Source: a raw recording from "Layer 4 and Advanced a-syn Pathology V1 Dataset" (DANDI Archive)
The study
Alpha-synuclein preformed fibrils, which seed Lewy-like aggregates, were injected into mouse primary visual cortex (V1), and neuronal calcium was later imaged there in vivo. One part covers layer 4 (Scnn1a-Cre:GCaMP8s mice, 3-6 months after injection); the other covers advanced pathology (Thy1-jRGECO1a mice, 11-13 months).

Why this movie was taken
It is one of many runs, not chosen for its content, and may be uneventful. It shows live Thy1-jRGECO1a mouse 1222 at 13 months; the file does not say whether it received fibrils or was a control. The run is labelled DG, read as drifting gratings; stimulus times are not stored. Two-photon imaging of jRGECO1a, a red calcium indicator in excitatory neurons: it brightens when they fire and does not label aggregates. Left: fluorescence, fixed contrast. Right: dF/F in the same field against each pixel's 30th percentile in this clip, black 0% to white +39%; fine speckle is noise, embossed edges are tissue motion. Raw frames 388-987 of 1500 (10 Hz), four averaged per frame (0.4 s), 150 frames, 0 to 59.6 s of clip time. Frames are rigidly aligned and smoothed in time and space, so brief events are blurred; bleaching is uncorrected. Scale not recorded; the view may be rotated or mirrored.

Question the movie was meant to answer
During a visual stimulation run, does calcium fluorescence in this V1 field change, and if so where and when?

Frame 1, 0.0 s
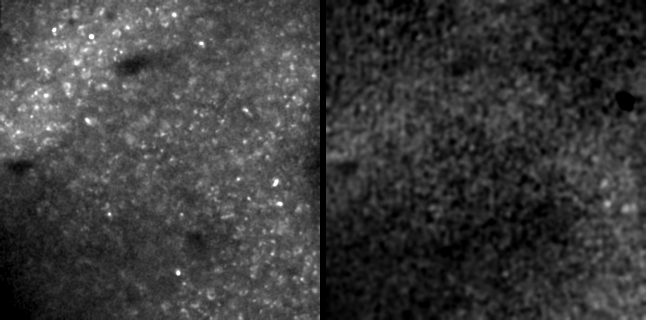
This is a living patch of primary visual cortex, where excitatory neurons carry jRGECO1a. When such a neuron fires, calcium enters through voltage-gated channels, binds the indicator and brightens it, then is pumped out over hundreds of milliseconds or more. Drifting gratings normally drive V1 cells selectively by orientation and direction, so a response should appear as scattered cells rising together with diffuse signal from their dendrites and axons (neuropil). The run asks whether such activity occurs here. Seeded alpha-synuclein could disturb it, but this mouse's treatment is unknown and aggregates are unlabelled.

Faint ring-like profiles in the fluorescence view are probably somata with indicator-poor nuclei. The compact bright puncta may be indicator held in lysosomes or, at 13 months, lipofuscin, so brightness alone does not mean firing. Dark patches are probably blood vessels or their shadows.

The network is mostly quiet now, with neuropil slightly above baseline in broad patches. A few cell-sized spots near one edge of the field are clearly raised, suggesting recently active neurons. Nearby, one compact, roughly soma-sized patch sits well below its own baseline. That spot must be brighter through most of the clip, perhaps because a cell there later raises its calcium, or because tissue shifts in depth.

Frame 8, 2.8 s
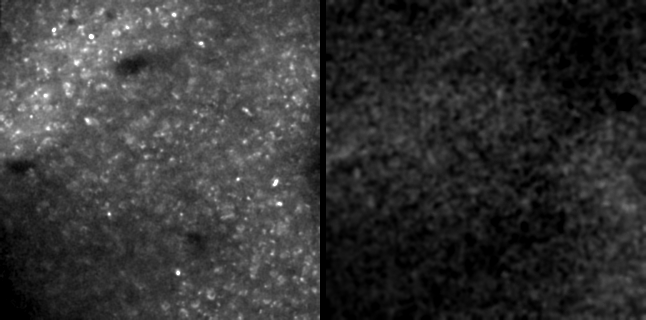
The active neurons near the edge are returning toward baseline at different times, as expected when firing slackens and calcium is pumped or buffered away. A neighbouring pair of raised, roughly soma-sized spots stays clear to about 1.6 s and is only faintly raised by 2.8 s. Another spot dims, recovers at about 1.6-2.4 s, then weakens by 2.8 s, which hints at renewed firing but is close to the flicker. A further spot beside them brightens between 0 and about 1.2 s, to roughly 10% above its surroundings, and has lost half of that by 2.8 s, so at least one cell there probably fired within the clip.

The neuropil in the nearby corner dips, rises again briefly at 1.6 s and then subsides, and the broad band across the middle of the field also dims after 2 s. Such diffuse loss could mean less shared input from many axons and dendrites. However, the bright puncta, which probably report calcium poorly, fade by a similar small fraction (about 1.4%, against 2% for the whole field), so bleaching or a slight depth shift probably contributes much of it. Stimulus timing is unknown.

The compact below-baseline patch persists almost unchanged, so it is not a momentary dip. Whatever raises its fluorescence later has not yet happened.

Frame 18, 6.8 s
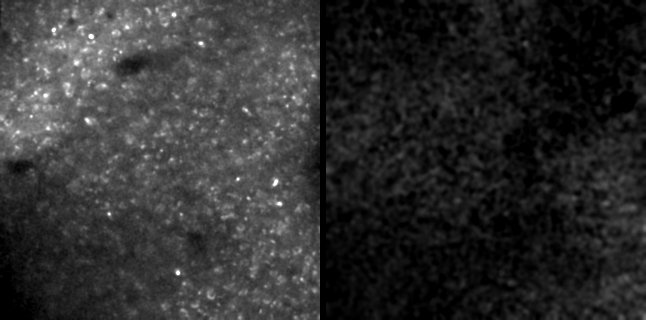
The neuropil goes through two brief, weak rises rather than settling steadily. The first spreads across most of the field, lifting from a low at 3.2 s to a small peak near 4.4 s, and is strongest along the edge next to the cluster of very bright puncta. The second is local: by 5.6 s the strongest signal lies farther along that edge, among ring-like somata in the corner, where it peaks around 6.0 s and drops within 0.8 s. The rest of the field is also somewhat dimmer by 6.8 s.

Both signals are diffuse and no soma clearly stands out, which fits many axons and dendrites gaining a little calcium together, probably through short bursts of shared input, then clearing it. The different places of the two rises suggest that the input is not identical across the field. A grating response or a change in arousal could do this. The tissue shows almost no sideways shift during these seconds, so lateral motion is an unlikely cause, though a small tilt or depth shift is not excluded.

The below-baseline patch remains low, apparently unaffected by either rise.

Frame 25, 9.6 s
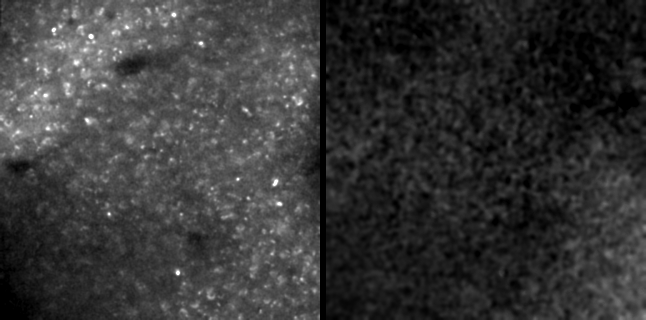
One excitatory neuron is starting to gain calcium, at the spot where the below-baseline patch sits, just as the corner neuropil rises again. The cell's centre is flat until 8.8 s, a little brighter at 9.2 s and about a third brighter than its quiet level at 9.6 s. Temporal smoothing spreads an event into the preceding frame, so its firing probably began close to 9.6 s. It still reads below its own reference, which must lie well above this quiet level, so the ratio does not show the rise yet.

The neuropil in the corner of ring-like somata and along the adjoining edge stays weak and roughly level to about 8.0 s, is slightly higher by 8.8 s, then climbs through 9.2 s to its highest level of this interval at 9.6 s. The rest of the field rises a little too. The signal is a diffuse gradient, so it probably reflects many axons and dendrites sharing growing input. The bright puncta barely change and the tissue does not shift sideways, which makes a general brightening from motion less likely, though a slow tilt is not excluded.

The neuron and the neuropil may therefore be responding to the same input, but one coincidence cannot show that, and without stimulus times neither can be tied to a grating.

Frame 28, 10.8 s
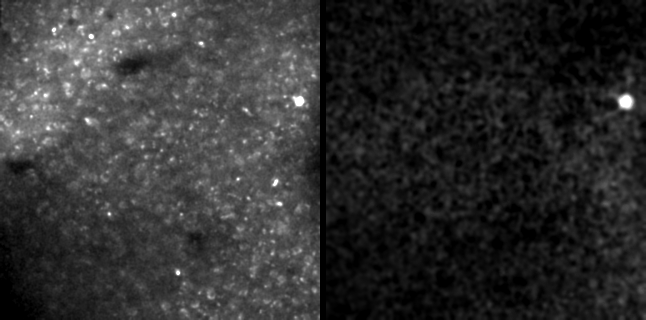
The neuron has gone from quiet to strongly active at the spot where the below-baseline patch sat, so that patch was this cell before its calcium rose. Its soma, already brightening at 9.6 s, is much brighter at 10.0 s yet on average still reads near or below its own reference. It is well above it by 10.4 s and reaches or exceeds the +39% ceiling by 10.8 s, so the climb takes little more than a second. A burst of spikes opening calcium channels probably explains this. Because the quiet level lies far under the reference, the ratio understates the rise: the soma's centre is now at least about 2.4 times its quiet fluorescence. The cell should stay bright or refire for much of the clip.

Neighbouring puncta hardly change, so a depth shift is an unlikely cause. A faint streak beside the soma could be a dendrite, but it is close to noise.

Meanwhile the corner neuropil dims from 9.6 s, most clearly by 10.4 s, so the cell outlasts that shared signal even though both began to rise together. Whether a grating drove it, or it fires abnormally, cannot be told.

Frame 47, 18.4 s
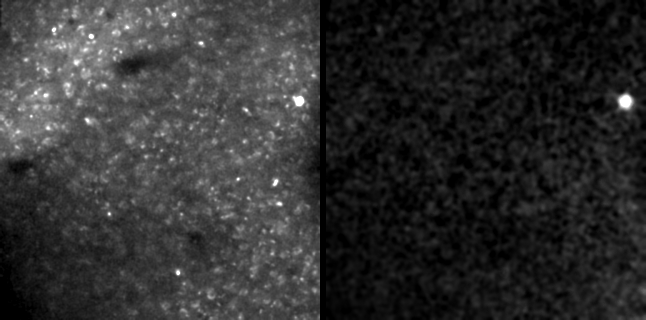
The newly active neuron is holding high calcium instead of recovering: its soma stays at or about the +39% ceiling for 7.6 s, and even its less saturated rim keeps nearly its full brightness. In Thy1-jRGECO1a visual cortex, signal after a grating response falls by half in under 0.2 s [PMC6181368], so this cell is probably firing repeatedly or clearing calcium poorly. Injury-related calcium overload could look the same. Both views are saturated at the soma, which could hide separate bursts. The neuron must fall later, since its reference level lies well below this plateau and the quiet start alone is too short to set it. A short streak on one side of the soma stands above its surroundings when the whole interval is considered, so it is probably a proximal dendrite carrying calcium too.

The surrounding network does not join in this plateau. Neuropil is slightly higher around 12.0-14.0 s and sinks to 16.8 s. It then rises abruptly across almost the whole field, peaking near 17.6-18.0 s, and is already falling at 18.4 s. Shared input of about a second could do this, but the bright puncta change by a similar fraction, so a brief depth shift may contribute. No other soma clearly activates, so the sustained response is confined to one visible cell.

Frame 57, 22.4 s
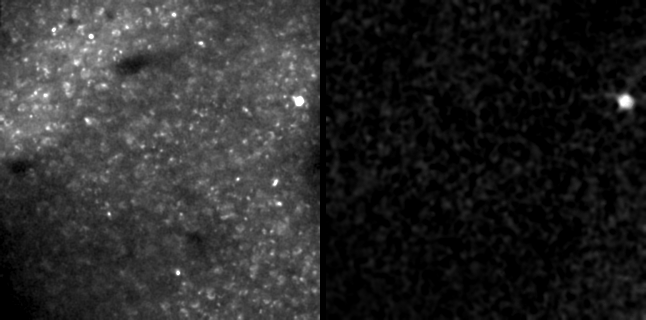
The highly active neuron still holds raised calcium, now about 12 s after it switched on, but it may be starting to recover. Its soma is bright throughout, yet by 22.4 s the saturated core is smaller and its margins softer than at 18.4 s. That suggests slower firing or calcium extrusion beginning to win, although saturation hides the size of any fall and a slight focus shift could contribute. A thin streak now runs from the soma for several soma widths, and shorter spurs beside the cell recur from 19.2 s. They leave from the same places as before, which favours calcium-filled dendrites, though motion is not excluded.

The neuropil follows a separate course. It dims by 19.2 s, stays low to 20.4 s, then rises to a weak peak at 21.6 s, strongest in the corner of ring-like somata, and falls by 22.4 s. This corner also rose near 6, 9.6 and 18.0 s, which fits recurring shared input, or repeated small tissue tilts. No other soma clearly activates.

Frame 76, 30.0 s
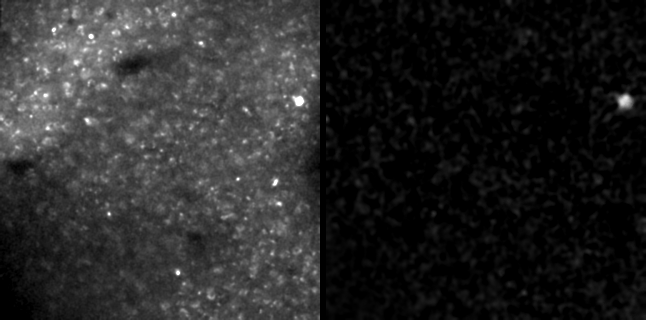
The highly active neuron is now losing calcium, but slowly and unevenly. Its soma first drops just below the +39% ceiling at about 24.4 s, recovers close to it at 26.0-26.4 s, then declines again and is grey rather than white by 29.6-30.0 s, almost 20 s after onset. A single burst should have cleared far sooner, so the cell is probably still firing at a falling and fluctuating rate, or is extruding a large calcium load slowly. Bleaching could add to the fall.

A thin process leaves the same side of the soma repeatedly until 28.8 s and is fainter at 30.0 s. This consistency favours a calcium-filled dendrite, although motion could also emphasise its edges.

Neuropil rises weakly and broadly near 23.6 s and more clearly at 26.0-26.4 s, when it is strongest around the neuron, then sinks back by 27.2 s. The 26 s rise follows those near 18.0 and 21.6 s at spacings of about 4 s, a regularity that could come from repeated gratings, although their times are not known. The soma's recovery at 26 s coincides with this rise, so it may share that input, though overlying neuropil or a small focus change could lift both. No other soma clearly joins.

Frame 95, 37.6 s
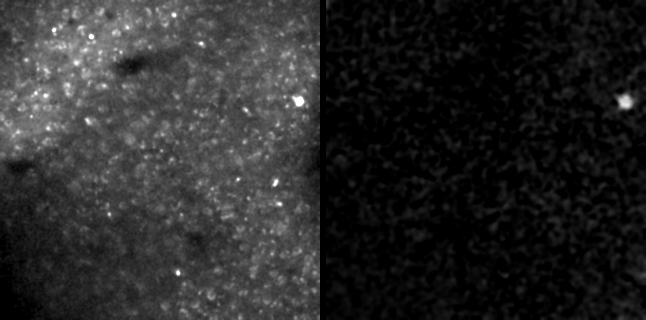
The highly active neuron has stopped recovering and holds its calcium at a raised but fluctuating level, now about 27 s after it switched on. Its soma sinks to about +26% over its reference by 32.4 s, climbs to about +35% at 34.0 s, sinks again by 36.0 s and returns to about +33% at 37.2 s, so at 37.6 s it is at least as bright as at 30.0 s. Continued firing that roughly balances extrusion is the likeliest cause, but impaired calcium handling would also produce such a plateau.

Neuropil falls and rises with it: it is low at 32.0 s, rises weakly across almost the whole field at 33.6-34.0 s, falls by 35.2 s and partly returns around 37.2 s. The soma's swings are larger than those of its surroundings and keep the same timing, so input shared with the network may be modulating its firing. The tissue also begins to jitter by small amounts at about 31.6 s, perhaps because the animal moves, and this could exaggerate the swings.

The fine streaks beside the soma change outline from moment to moment, probably through this jitter. Averaged over these seconds they still leave the soma at the same two places as before, which favours two dendrites sharing its calcium. No second soma clearly activates.

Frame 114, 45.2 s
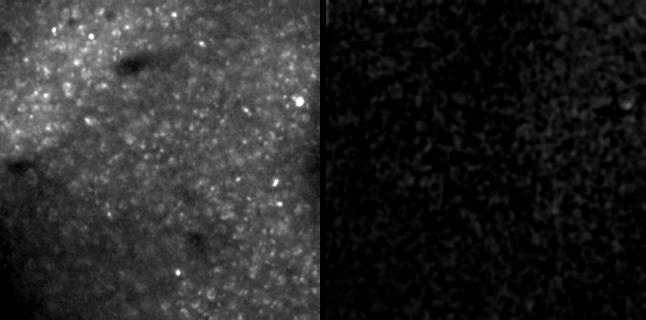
The highly active neuron is finally losing much of its excess calcium, after holding a high level for about 30 s. Its soma stays light grey to near white through 40.0 s, falls quickly at 40.4-41.2 s, lingers at a dimmer level to 42.8 s, then drops again to read close to its reference by 43.6-44.0 s. This is probably firing slowing or stopping in two steps while pumps clear a large load, since a few seconds is slow for a single short burst. Neighbouring puncta keep their brightness, so bleaching or a broad focus shift is unlikely to explain the fall.

Recovery is incomplete: the reference lies well above the early quiet level, the soma still looks very bright in fluorescence, and its rim keeps roughly 40% of the original rise. Short spurs around it disappear by 41.6 s, which fits proximal dendrites losing calcium with it.

Neuropil is low at 44.0 s, then rises weakly by 45.2 s, mainly on the neuron's side of the field. One part of the soma brightens slightly too, perhaps through shared input, though a small tissue shift could do the same.

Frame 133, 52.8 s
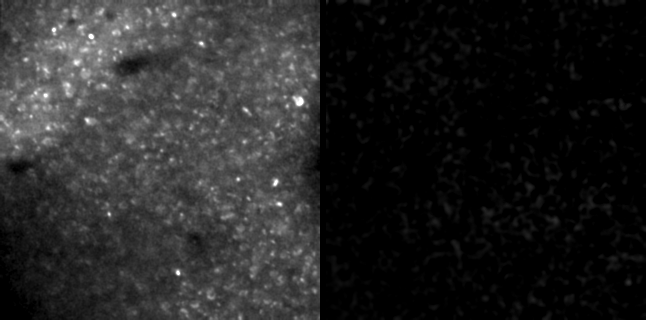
The formerly active neuron has stopped its fast calcium loss and now stays near its reference, with no return to the earlier plateau. Its soma is almost at reference by 46.4 s, is modestly raised at 50.4 and 51.6 s, and is nearly back by 52.8 s. That small bump could be a few spikes, but it is close to the effect of tissue motion. The cell still looks very bright in fluorescence, and its reference lies above the early quiet level, so it probably retains extra calcium through low-rate firing or slow extrusion. Readings below reference are clipped to black, however, so a slow further decline could go unseen.

Neuropil drops at 46.4 s, rises weakly and diffusely by 50.4 s and subsides by 52.8 s, resembling the earlier weak fluctuations in shared input. In between, short parallel streaks spread across the field at 47.6-48.8 s, including beside stable bright puncta, which indicates tissue movement rather than many cells firing. No second soma clearly activates.

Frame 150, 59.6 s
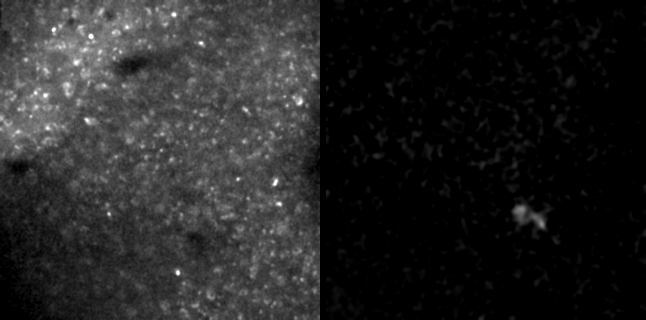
The long-active neuron is clearing more of its retained calcium, and in the last second a new, separate source switches on elsewhere in the network. The old cell's soma stays very bright in fluorescence through 56.0 s, then shrinks and dims from 57.2 s until about 59 s. By 59.6 s its rim is back at the early quiet level, but its centre is still roughly 40% brighter than before the event, so clearance is advanced and not complete. Its ratio, already clipped to black, cannot show this fall. Nearby puncta largely keep their brightness, so extrusion after firing stops is likelier than a focus shift. This supports the earlier reading that the cell had retained calcium, and makes irreversible overload less likely.

Neuropil rises weakly and broadly near 54.8-55.2 s, falls by 56.0 s, and is slightly higher at 57.2-57.6 s around where the new signal later appears, then subsides. Nothing stands out there at 58.4 s. From about 58.8-59.2 s two joined, roughly soma-sized patches rise together, reaching close to 20% above their surroundings at 59.6 s, while the surroundings stay quiet. They may be neighbouring neurons firing together, or one neuron and its dendrite. The clip ends before any decay, and without stimulus times a grating response cannot be claimed.

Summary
Excitatory V1 neurons carry jRGECO1a, which brightens as spikes let calcium in and dims as pumps remove it. Most of this network stayed quiet. Neuropil, probably axons and dendrites sharing input, rose weakly and repeatedly (near 4.4, 6, 9.6, 13.6, 18, 21.6, 26, 34, 37.2, 45.2, 50 and 55 s). Many of these rises keep a cycle of about 4.0 s. The slow overall decline, about 6% by the end, is probably mostly bleaching or drift, because the bright puncta fade at least as much.

One neuron near the field's edge, quiet until about 9.2 s, switched on at 9.6-10.8 s, rising at least 2.4-fold. It held high calcium until about 40 s, with partial dips at 24.4, 30, 32.4 and 36 s. Its signal dropped in two steps at 40.4-43.6 s, leaving roughly 40% of the rise at its rim. The soma dimmed again from 57.2 s but its centre was still above the quiet level at 59.6 s. Two thin processes brightened and faded with it, probably dendrites. Repeated firing with gradual clearance is the likeliest cause. At 58.8-59.6 s, two joined, roughly soma-sized patches rose elsewhere, and the clip ended before any decay.

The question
Yes, calcium fluorescence changes, mainly in one neuron near the field's edge. It is low to 8.8 s, rising at 9.6 s, strongly raised from 10.8 to 40 s, and partly recovered by 59.6 s, when a second source is active away from it. A few cell-sized spots were also raised in the first seconds.

The neuropil rhythm is the best hint of a visual response. Its 4.0 s period and timing hold in both halves of the clip, and sideways motion does not follow it. Three other grating runs, one from this mouse and two from other mice, show the same period, peaking at the same point of the cycle to within 0.2 s when timed from the start of recording. One spontaneous run and this mouse's 12-month grating run do not clearly show it. It is therefore probably locked to the stimulus. However, it is small, about 0.6% of the field signal, and nearly as large in dim tissue as in bright, so stray light from the screen cannot be excluded. In other work, V1 neuropil responds strongly to moving gratings [PMC5519560].

No soma can be tied to a grating from one clip, and nothing here links activity to alpha-synuclein. Bleaching, jitter after about 31.6 s, averaging and a reference taken within the clip obscure weak or brief events.

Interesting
1. One neuron kept its calcium raised for nearly 50 s. This could be sustained firing, a local seizure-like state, or poor calcium extrusion or release from stores. I am confident of the long elevation but not of the cause: the indicator's half-decay in these mice is under 0.2 s after gratings [PMC6181368], so the indicator alone is too fast to explain it. Fibril-injected mice in another study had more frequent and larger cortical calcium transients [PMC8643497], but this mouse's treatment is unknown. Targeted patch recording during imaging and later aggregate staining would test the causes.

2. The neuron may be following the network while it is raised. Its onset coincides with the 9.6 s neuropil peak, and at 29-40 s its swings track nearby neuropil closely (correlation about 0.8). I am moderately sure of the coincidence, less of shared firing, because jitter and overlying neuropil also contribute. Raw soma traces with neuropil and motion correction would test it.

3. The 4 s rhythm could be a neuropil response to gratings or screen light reaching the detector. The rhythm is fairly certain, its source is not. Recorded stimulus times and a run with the screen on but the laser off would separate them.

